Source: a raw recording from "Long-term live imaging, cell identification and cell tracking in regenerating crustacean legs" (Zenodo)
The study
The authors amputate legs of adult transgenic crustaceans, Parhyale hawaiensis, and film them through the transparent cuticle for days by confocal microscopy, to follow and track individual cells. Animals were heat-shocked (45 min, 37 C) 12-24 h before amputation to induce the nuclear label.

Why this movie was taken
It is one of 22 recordings collected to document leg regeneration live and supply images for cell tracking. A T5 leg, cut at the distal carpus, is glued by its cuticle to a coverslip, without continued anaesthesia, at 26-27 C. Grey is H2B-mRFPruby in nuclei; cuticle and granular cells may autofluoresce. Proximal is left, the amputation site right. There are 336 frames, about 20 min apart, from 0 h (shortly after amputation) to 112 h; 0.31 µm per pixel. Each frame is a maximum projection of z planes 3-10 only, so depth is lost and other planes are not shown. Heat shocks are typically repeated during imaging (times unknown here), and brightness drops abruptly at about 14 and 20 h, probably for technical reasons, so brightness is not a biological readout. The time stamp and scale bar are blacked out; the black wedge at upper right is probably outside the imaged field.

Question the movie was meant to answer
How do cells and tissues in the leg stump behave after amputation, where and when?

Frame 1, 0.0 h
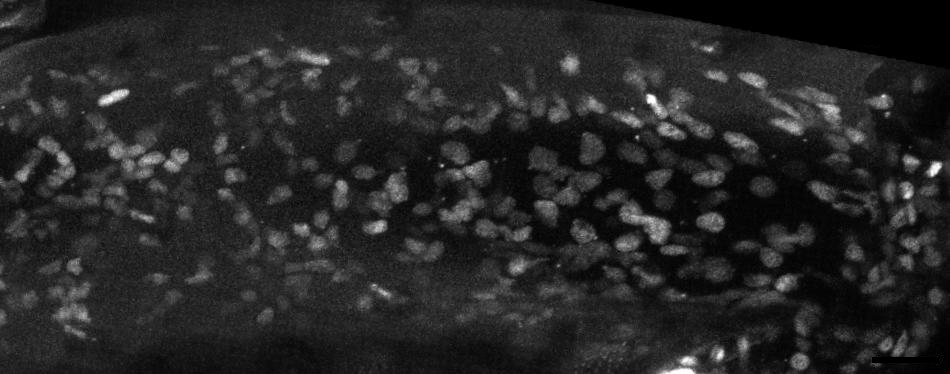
The system is the stump of an adult Parhyale leg, cut at the distal carpus. A single-layered epidermis lines the cuticle it secretes and encloses muscle, nerves and channels of blood (haemolymph) carrying haemocytes. In an intact adult leg, this epidermis is largely quiescent between moults. From other work in Parhyale, haemocytes and clotted haemolymph seal the cut with a melanised scab, epidermal cells move in beneath it, and cells near the wound later divide and form a new leg tip, which is released at the next moult. The epidermis and muscle are rebuilt by separate, lineage-restricted progenitors. H2B-mRFPruby marks chromatin, so the movie can reveal migration, division and death, but not cell type directly.

Just after the cut, the stump still looks like resting tissue. Well-spaced, smooth oval nuclei with finely textured interphase chromatin occupy the distal carpus, many of them probably epidermal, while elongated nuclei lie along the flank, roughly parallel to the leg axis. I see no convincing mitotic figures; the joined pair in the close-up is more likely overlapping or irregular nuclei. Small, closely packed nuclei near the cut may include haemocytes or damaged tissue, but one frame cannot show whether they were recruited there. Wound closure cannot yet be judged.

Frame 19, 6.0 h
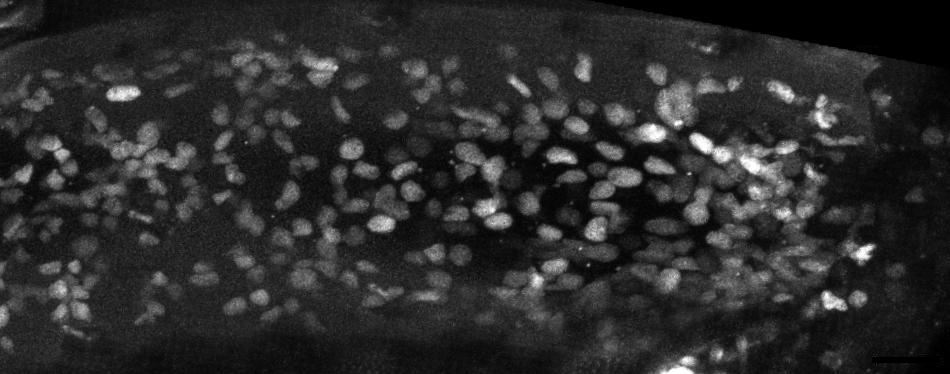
The stump is reorganising around its wound, mainly by moving and losing cells. Nuclei begin to gather just proximal to the cut at about 2 h, and by 5-6 h they form a dense, overlapping band across the distal carpus. The far proximal nuclei largely hold their places, so the response is local. Such rapid crowding, without convincing mitotic figures, favours migration, haemocyte recruitment or tissue retraction over proliferation. The band is probably a mixture of haemocytes and epidermal cells drawn toward the wound, though H2B cannot separate them.

Most of the small nuclei beside the cut fade or disappear by 5-6 h, leaving a few bright, irregular remnants beyond the band. This fits damaged tissue dying or being cut off by a forming plug; retraction, movement out of the imaged planes or light absorption by melanin could also contribute. The band may mark where living tissue is separating from the future scab, but a continuous epidermis across the wound is not yet demonstrable.

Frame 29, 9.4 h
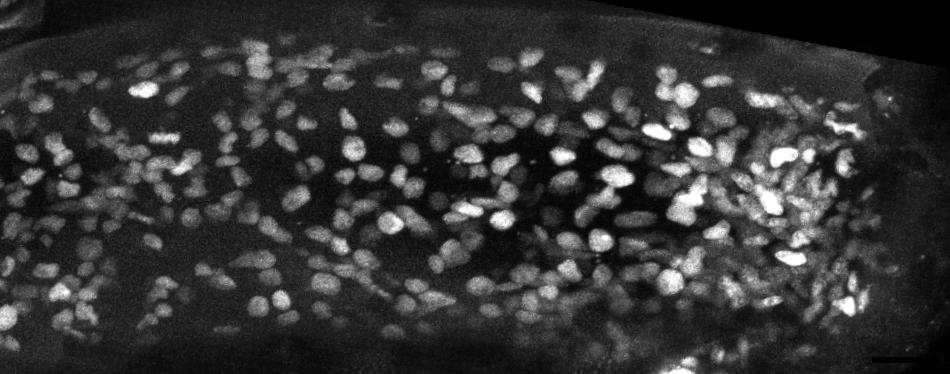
Cells keep accumulating at the wound and now spread distally. At 6 h the crowd thinned out short of the cut, but by 9.4 h small, often elongated nuclei fill much of that gap and end along a ragged edge spanning most of the stump. The 6 h band was therefore not a fixed border between living tissue and scab.

Within the crowd, nuclei change neighbours and shape so fast that many cannot be matched between frames, while more proximal nuclei mostly shift only slightly. Such mobility suits haemocytes building a plug, probably mixed with epidermal cells. One large, bright, mottled nucleus is rounded at 8.4 h, then probably the same nucleus lengthens and moves about 10 µm distally by 9.4 h, as expected of a motile cell squeezing through the crowd.

Along the proximal flanks, more elongated nuclei become visible, perhaps cells stretching toward the wound, though a focus shift could also reveal them. Far proximally, more than 200 µm from the cut, one cell enters mitosis: its round nucleus brightens at 8.7 h, becomes a ragged chromosome mass at 9.0 h and is aligned as a metaphase plate at 9.4 h. Nothing yet links this division to the wound, and a closed epidermis remains unproven.

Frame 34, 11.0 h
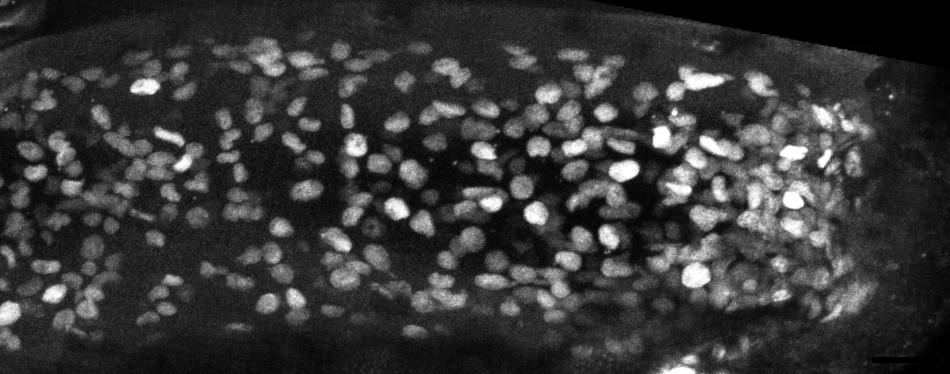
Cells behind the wound now move distally one by one, while the wound margin itself hardly advances. A bright nucleus in mid-stump glides about 10 µm toward the cut in 1.6 h, and the large round nucleus just behind the crowd moves 7–8 µm. Some neighbours and most far-proximal nuclei shift much less, so this is not simply drift of the stump. Directed migration is likely, either of epidermal cells or of haemocytes.

At the wound, nuclei keep turning, changing shape and exchanging neighbours within a similar boundary. The crowd is still rearranging, probably packing into a plug or cell layer, but a closed epidermis cannot be identified.

The proximal mitotic cell stays in metaphase for the whole interval. Its plate remains in place but rocks back and forth through a large angle, as plates do when the spindle turns before anaphase; sister chromatids have not yet parted. The slender flank nuclei become less apparent, weakening the earlier idea of sustained stretching there.

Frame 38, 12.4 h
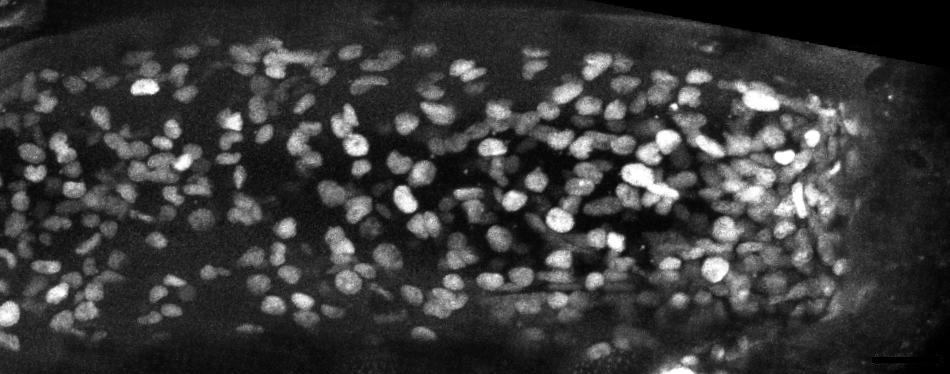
Cell movement behind the wound continues, but individually and in bursts. One bright, elongated nucleus along a flank barely moves until 11.4 h, then advances about 15 µm toward the cut by 12.0 h before slowing, for roughly 18 µm overall. Several mid-stump nuclei travel about 6–7 µm distally, while a spindle-shaped nucleus near the fast one stays put. Such contrasts favour active migration over tissue being drawn in as a sheet; either haemocytes or epidermal cells could be responsible.

The wound-edge cells do not gain ground. Their boundary becomes straighter and perhaps slightly more proximal, with slender nuclei lying along it from 11.7 h. These cells are probably flattening against the plug, but a continuous epidermis remains unproven.

The far-proximal mitotic cell completes its division. Its plate persists to 11.4 h, two parallel chromatid sets stand apart at 11.7 h, and two rounded daughter nuclei lie at the same site at 12.0–12.4 h. It spent about two hours in metaphase. Cells can therefore divide in the stump within the first half-day, but this one lies far from the wound and its trigger and lineage are unknown. Streaks reappearing along the other flank could be stretched cells or a focus shift.

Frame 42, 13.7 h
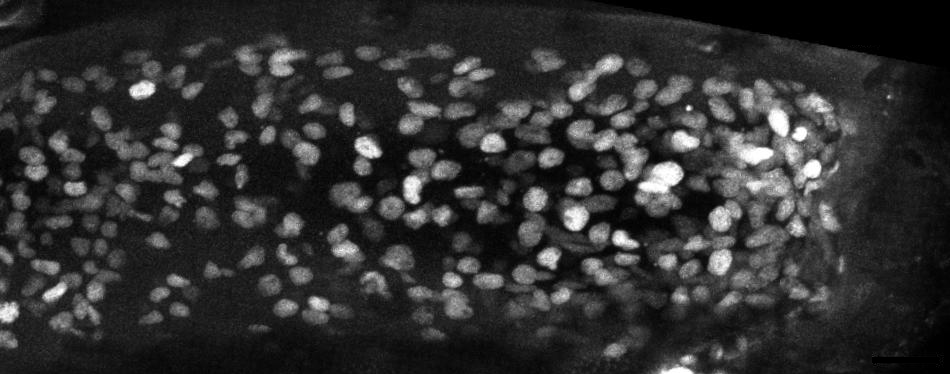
A second cell division occurs, again far from the wound. Roughly 230 µm proximal to the margin, a narrow chromatin bar, already visible at 12.4 h, separates into two parallel bars by 13.0 h, as expected when sister chromatids part in anaphase. Two ordinary-looking nuclei lie nearby at 13.7 h, probably the daughters. The two daughters of the earlier proximal division also remain distinct, so both cells divided normally. Two divisions cannot show that wounding triggered them, and neither lies where new tissue would be needed to close the wound. In mid-stump, another nucleus becomes clumpy and irregular from 13.4 h; it could be entering mitosis, dying or being dented by its neighbours.

At the wound, cells are still relocating rather than visibly dividing. One elongated nucleus advances about 14 µm distally at a fairly steady pace. A rod-shaped nucleus slides about 10 µm along the margin by 13.0 h, then stops and shortens, while a large oval one turns as it follows the corner of the stump. The margin itself hardly moves, so cells are probably redistributing along the plug; a continuous epidermis remains unproven.

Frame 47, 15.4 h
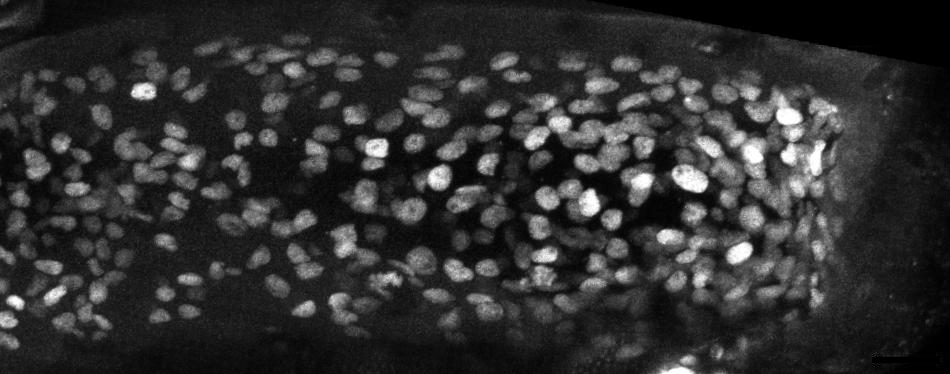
The stump is still remodelling mainly by cells migrating toward the wound, each at its own speed. One elongated nucleus behind the crowd hardly moves until 14.0 h, then advances about 14 µm distally by 15.4 h, becoming more compact. A mid-stump nucleus advances about 9 µm, while a bright far-proximal one stays put. A large bright nucleus separates from the bar-shaped one touching it, moving about 7 µm distally as the bar slips slightly back. These are probably two independent cells parting rather than sister chromatids. Haemocytes or epidermal cells could be responsible.

At the margin, slender nuclei increasingly line up parallel to the cut without advancing, consistent with flattening against a plug; a closed epidermis remains unproven.

Not every odd nuclear shape here is mitosis. A nucleus that narrows to a bar at 14.4 h and looks two-lobed at 14.7 h is a single compact nucleus again by 15.4 h, so it was probably deformed while moving. The clumpy mid-stump nucleus stays dented until about 14.7 h and then smooths, without separating or fragmenting; it was probably an interphase nucleus squeezed by its neighbours rather than a dying one. Close beside it, a different nucleus shows coarse, sprawling chromatin at 15.0–15.4 h, probably entering mitosis.

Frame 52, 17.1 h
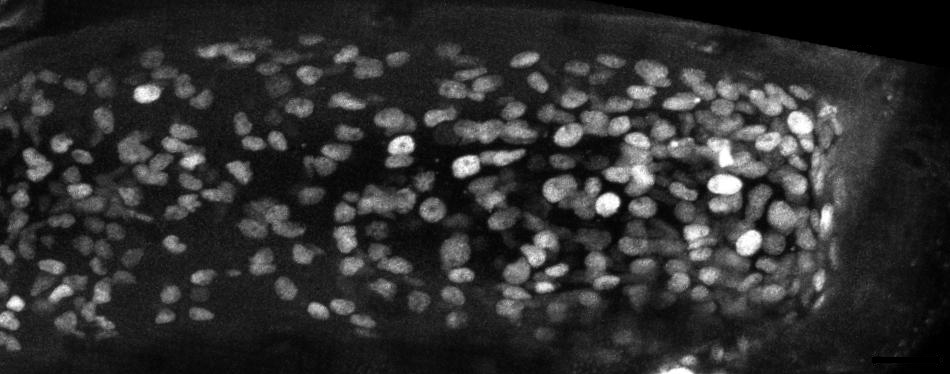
The stump now divides cells closer to the wound while migration continues. About 85 µm behind the margin, a nucleus with coarse, mottled chromatin at 15.4 h condenses into a bar by 16.0–16.4 h, has become two parallel bars by 16.7 h and two compact daughter nuclei by 17.1 h, a clear passage from prophase through anaphase. Its lineage, and whether wounding triggered it, remain unknown. The dented nucleus beside it lengthens at 15.7–16.0 h but stays a single intact nucleus through 17.1 h, so it neither died nor divided.

Several bright mid-stump nuclei advance 8–11 µm distally while a far-proximal one barely shifts, again favouring active migration.

At the margin, one slender nucleus slides about 19 µm parallel to the cut, mostly between 15.7 and 16.4 h. By 17.1 h thin nuclei form a nearly single file there, with rounder nuclei behind. This resembles an epidermal sheet spreading under the plug, but flattened haemocytes could look the same, and continuity is unproven.

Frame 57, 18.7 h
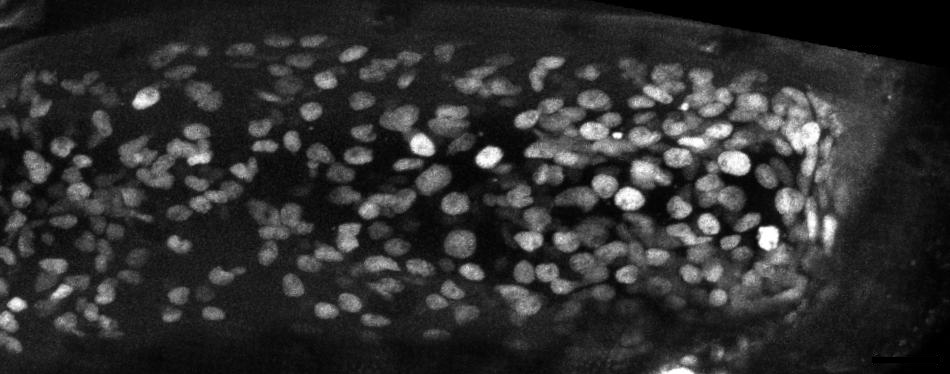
The stump is still sending cells toward the wound while clearing chromatin debris and perhaps starting a division beside it. Several bright mid-stump nuclei advance about 6–7 µm distally, while the far-proximal one barely shifts, so local migration continues.

About 20 µm behind the margin, a large oval nucleus moves distally, rounds up by 17.7–18.1 h, then abruptly shrinks into a bright, lobed mass at 18.7 h. This is probably chromosome condensation in prometaphase; pyknosis is the alternative, and separation of sister chromatids would decide it.

Nearby, an irregular bright body narrows into a neck at 17.4 h and appears to shed a small dense fragment, which drifts proximally until 18.4 h. Other compact specks persist, one apparently moving about 15 µm proximally, against the main migration. These are probably remains of dying cells, perhaps carried by phagocytic haemocytes.

At the margin, slender nuclei now lie in at least two overlapping rows without advancing. This weakens my single-file reading: flattened haemocytes may be layered with any epidermis.

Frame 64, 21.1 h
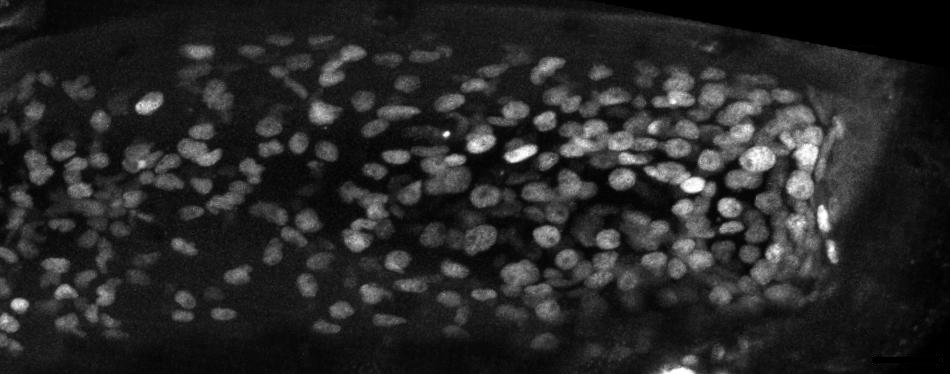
The stump completes a division beside its wound, confirming that the bright lobed mass was a mitotic cell rather than a pyknotic one. The chromatin lines up as a plate by 19.1 h, and sister sets part by 19.4 h, roughly parallel to the cut. By 20.1 h two compact daughters are rounding up; they are about 12 µm apart by 21.1 h. Proliferation now reaches the wound region, but the cell's lineage and its trigger remain unknown.

Migration continues: two bright mid-stump nuclei advance about 18 and 20 µm distally, while the far-proximal one shifts only about 2 µm. One dense speck travels about 53 µm proximally in uneven steps while another stays nearly still until it fades. This strengthens the idea of debris carried by motile phagocytes, although haemolymph flow could contribute.

At the margin, slender nuclei shift slightly as rounder nuclei pack behind them. The layering is less distinct, but the brightness drop near 20 h limits comparison, and wound closure remains unproven.

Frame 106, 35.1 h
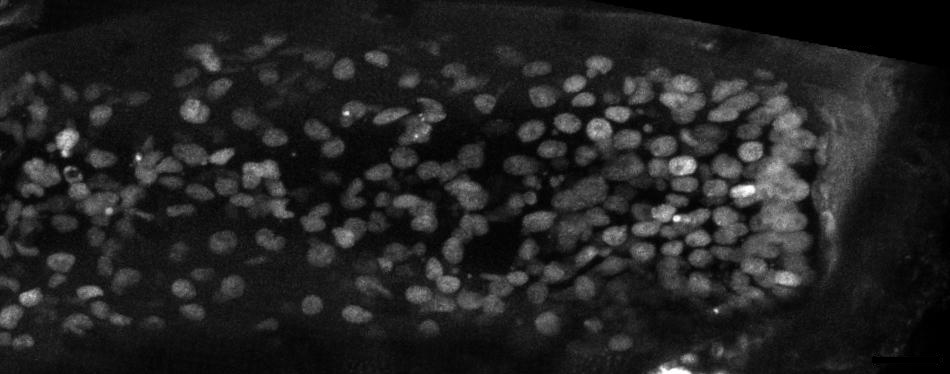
The stump appears to be separating living tissue from its scab. The slender nuclei along the plug dwindle after about 28 h, and by 32.8–35.1 h a nearly continuous band of crowded, overlapping nuclei lies behind a dark gap. This band is probably a wound epidermis thickening as it detaches, the best evidence for closure so far, although the projection cannot prove continuity. My suggestion that the slender nuclei were the epidermal sheet now looks weaker; many were probably haemocytes or cells left in the plug, though fading or focus could also hide them.

Migration now reaches further back. One mid-stump nucleus advances about 37 µm, and the far-proximal one, nearly still until about 28 h, then moves about 12 µm distally.

Three cells divide early in this interval. Two large mid-stump nuclei, roughly 110 µm behind the margin, form plates at 21.4 and 24.7 h and separate their chromatids by 22.1 and 25.1 h. A large nucleus beside the margin condenses at 23.1–23.4 h and is in anaphase at 23.7 h, its sets about 10 µm apart. Division is thus scattered rather than confined to the wound; the lineage of these cells is unknown. Dense round bodies recur among the distal cells from 25.7 h, suggesting continuing death and debris clearance.

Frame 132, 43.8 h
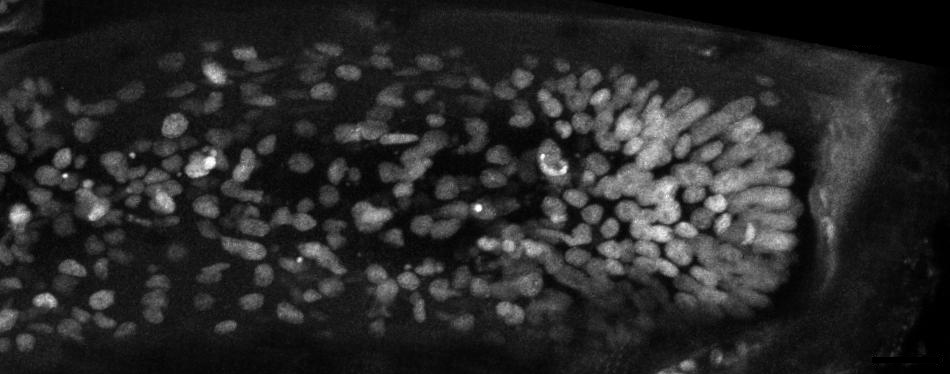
The epidermis at the stump tip is reorganising into a tall, columnar, probably pseudostratified epithelium. The crowded band seen at 35.1 h resolves by 38–40 h into elongated nuclei lying along the leg axis; by 42.5–43.8 h they fan out perpendicular to a rounded tip and extend along its flanks. Lengthening cells packed side by side would produce this palisade. Its unbroken outline, slightly withdrawn from the scab and more clearly so at the corners, is the strongest evidence yet for wound closure, although other planes could hide gaps.

Cells now divide within this epithelium: a metaphase-like plate lies close to the tip at 40.8 h. At 43.5 h one cell is at metaphase while another, with coarse chromatin at 43.1 h, has separated its chromatid sets by about 10 µm, and at 43.8 h a further plate lies about 15 µm behind the tip. Proliferation probably helps the crowding, with migration also contributing; these few figures cannot give their shares.

Behind the palisade, a cluster of dense chromatin fragments appears at 36.4 h and shifts about 20 µm proximally. By 43.8 h bright inclusions sit within a large, ring-like body, probably a phagocytic haemocyte digesting dead cells.

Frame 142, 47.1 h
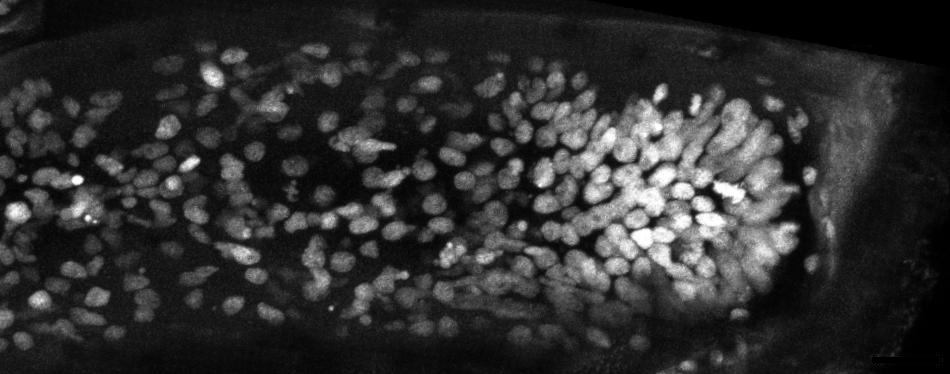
The epithelium at the stump tip has entered a burst of proliferation, without advancing toward the scab. Coarsely condensed chromatin and a pair of parallel bars lie at its outer edge by 44.5 h. At 46.1 h another cell, further back, is clearly in anaphase, its chromatin sets about 8 µm apart. By 47.1 h there is a ragged metaphase-like plate near the tip and a smaller one on a flank. Division is probably now a major source of the crowding.

Several figures lie at the outer, cuticle-facing edge of the sheet, which fits nuclei moving apically to divide, as in other pseudostratified epithelia. The small rounded nuclei that appear outside the palisade from 45.5 h are different: by 46.8–47.1 h they lie free around the tip, in the gap beneath scab and cuticle. They are probably motile haemocytes; in other Parhyale legs, motile, probably phagocytic cells enter this space as the epidermis detaches [PMC5079749]. Extruded cells are an alternative. The palisade looks less orderly, with rounder nuclei at its core, perhaps from mitotic rounding or a focus shift.

In mid-stump, a dying cell or its debris breaks up: a compact body becomes several dense pieces that change arrangement in every frame, briefly forming a cross at 47.1 h. The presumed phagocyte loses its ring shape by 44.5 h, though bright inclusions linger there until 46.5 h.

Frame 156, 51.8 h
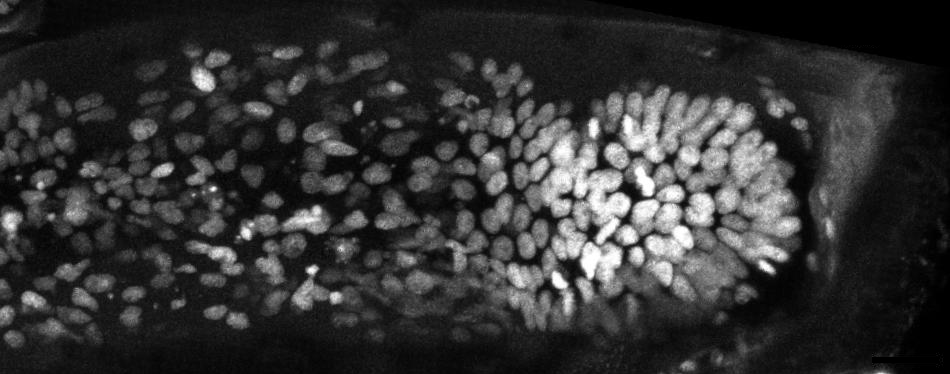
The epithelium at the stump tip keeps proliferating and becomes more ordered, while its distal edge hardly advances. Cells separate their chromatin at 48.5 and 49.5 h. At 50.1 h, two compact chromatin sets face each other about 11 µm apart in late anaphase or telophase, beside a ragged prometaphase-like figure that has itself separated into two sets by 50.5 h. At 51.8 h another anaphase-like pair lies about 10 µm apart, with a metaphase plate, a bar and other condensed figures nearby. A cell can thus pass from prometaphase to anaphase within about 20 min, far faster than the first proximal division in the resting stump. Dark, histone-free space around several figures fits cells rounding up to divide.

The central nuclei now look like an evenly packed mosaic, while those around the rim form spokes. This probably shows a domed epithelium end-on at its centre and side-on at its edges, so the rounder core I noted at 47.1 h need not mean lost order. The pairs separate along the sheet, which would enlarge its area. Packing also extends proximally, through division, cell recruitment or both.

In mid-stump, the fragments that formed the cross scatter by about 48 h, and other bright pieces keep changing, consistent with continued cell death and debris clearance.

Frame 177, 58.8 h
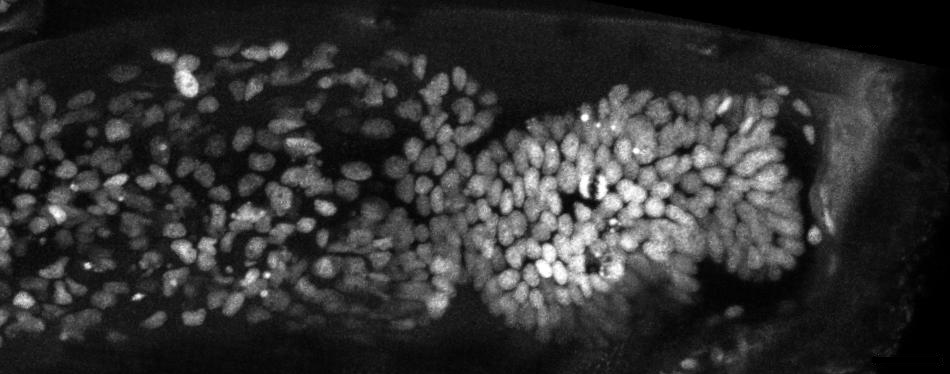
The regenerating epithelium is starting to take shape as well as proliferate. A notch appears on one flank by about 56.5 h and deepens by 58.8 h, marking off a distal lobe roughly 30 µm long; further back, indentations on both flanks set the tip mass off from the more proximal sheet. These may be early folds between the future dactylus, propodus and remaining carpus, although the limited planes could exaggerate a notch, and segment identity cannot be read from H2B.

Growth continues throughout, with separating chromatin sets at 54.2, 55.5, 57.5 and 58.8 h, some 4–9 µm apart. The tip scarcely advances, whereas the proximal indentation shifts more than 10 µm proximally and a bright far-proximal nucleus retreats about 5 µm. In other Parhyale legs the proximal, non-proliferating tissue retracts once it has detached from the cuticle, making room for distal growth [PMC5079749]. The same may be happening here, although expansion against the scab could also push tissue back.

Dense, round bodies persist along the flank opposite the notch from 54.2 h, and a fragmented body appears within the epithelium at 58.8 h, probably dying cells.

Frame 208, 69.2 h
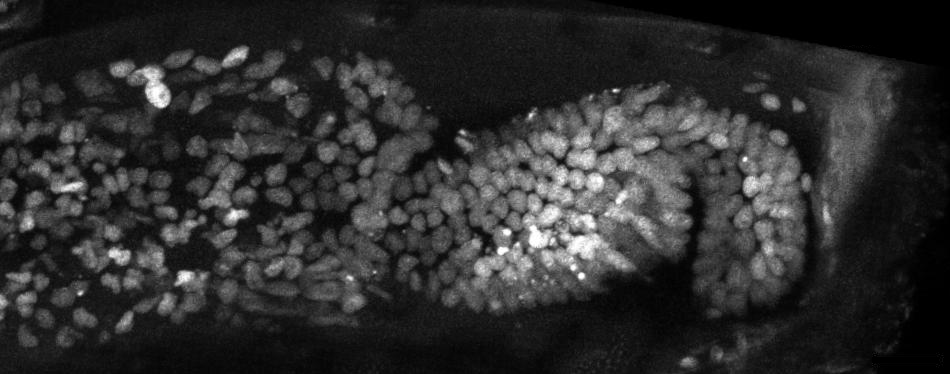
The regenerating epithelium is folding into separate leg parts. The flank notch becomes a narrow cleft, deepening mainly between 60.5 and 64 h and sharply defined and at least 30 µm deep by 69.2 h. This persistence makes a real fold much likelier than an effect of the limited planes. Tall nuclei stand side-on along its proximal wall, while the opposite flank stays continuous like a hinge, so the distal lobe hooks round. At 62–64 h, part of that lobe shows nuclei ringed around a darker core, as expected of an epithelial sleeve. The cleft may mark a future joint, but segment identity remains unproven.

The tip still barely advances, yet the lobe lengthens sideways by about 13 µm and the proximal constriction retreats nearly 20 µm. The bright far-proximal nucleus retreats about 9 µm. Growth confined by scab and old cuticle probably promotes folding, with tissue pushed back, actively retracting, or both.

Cells keep dividing while the sheet folds: chromatid sets separate within the regenerate at 59.2, 60.2, 65.2, 68.9 and 69.2 h, and once behind the constriction at 63.2 h. Most figures last only one frame, so brief divisions are easily missed. Dense bodies persist within the epithelium and along its outer flank, suggesting continuing cell death or debris.

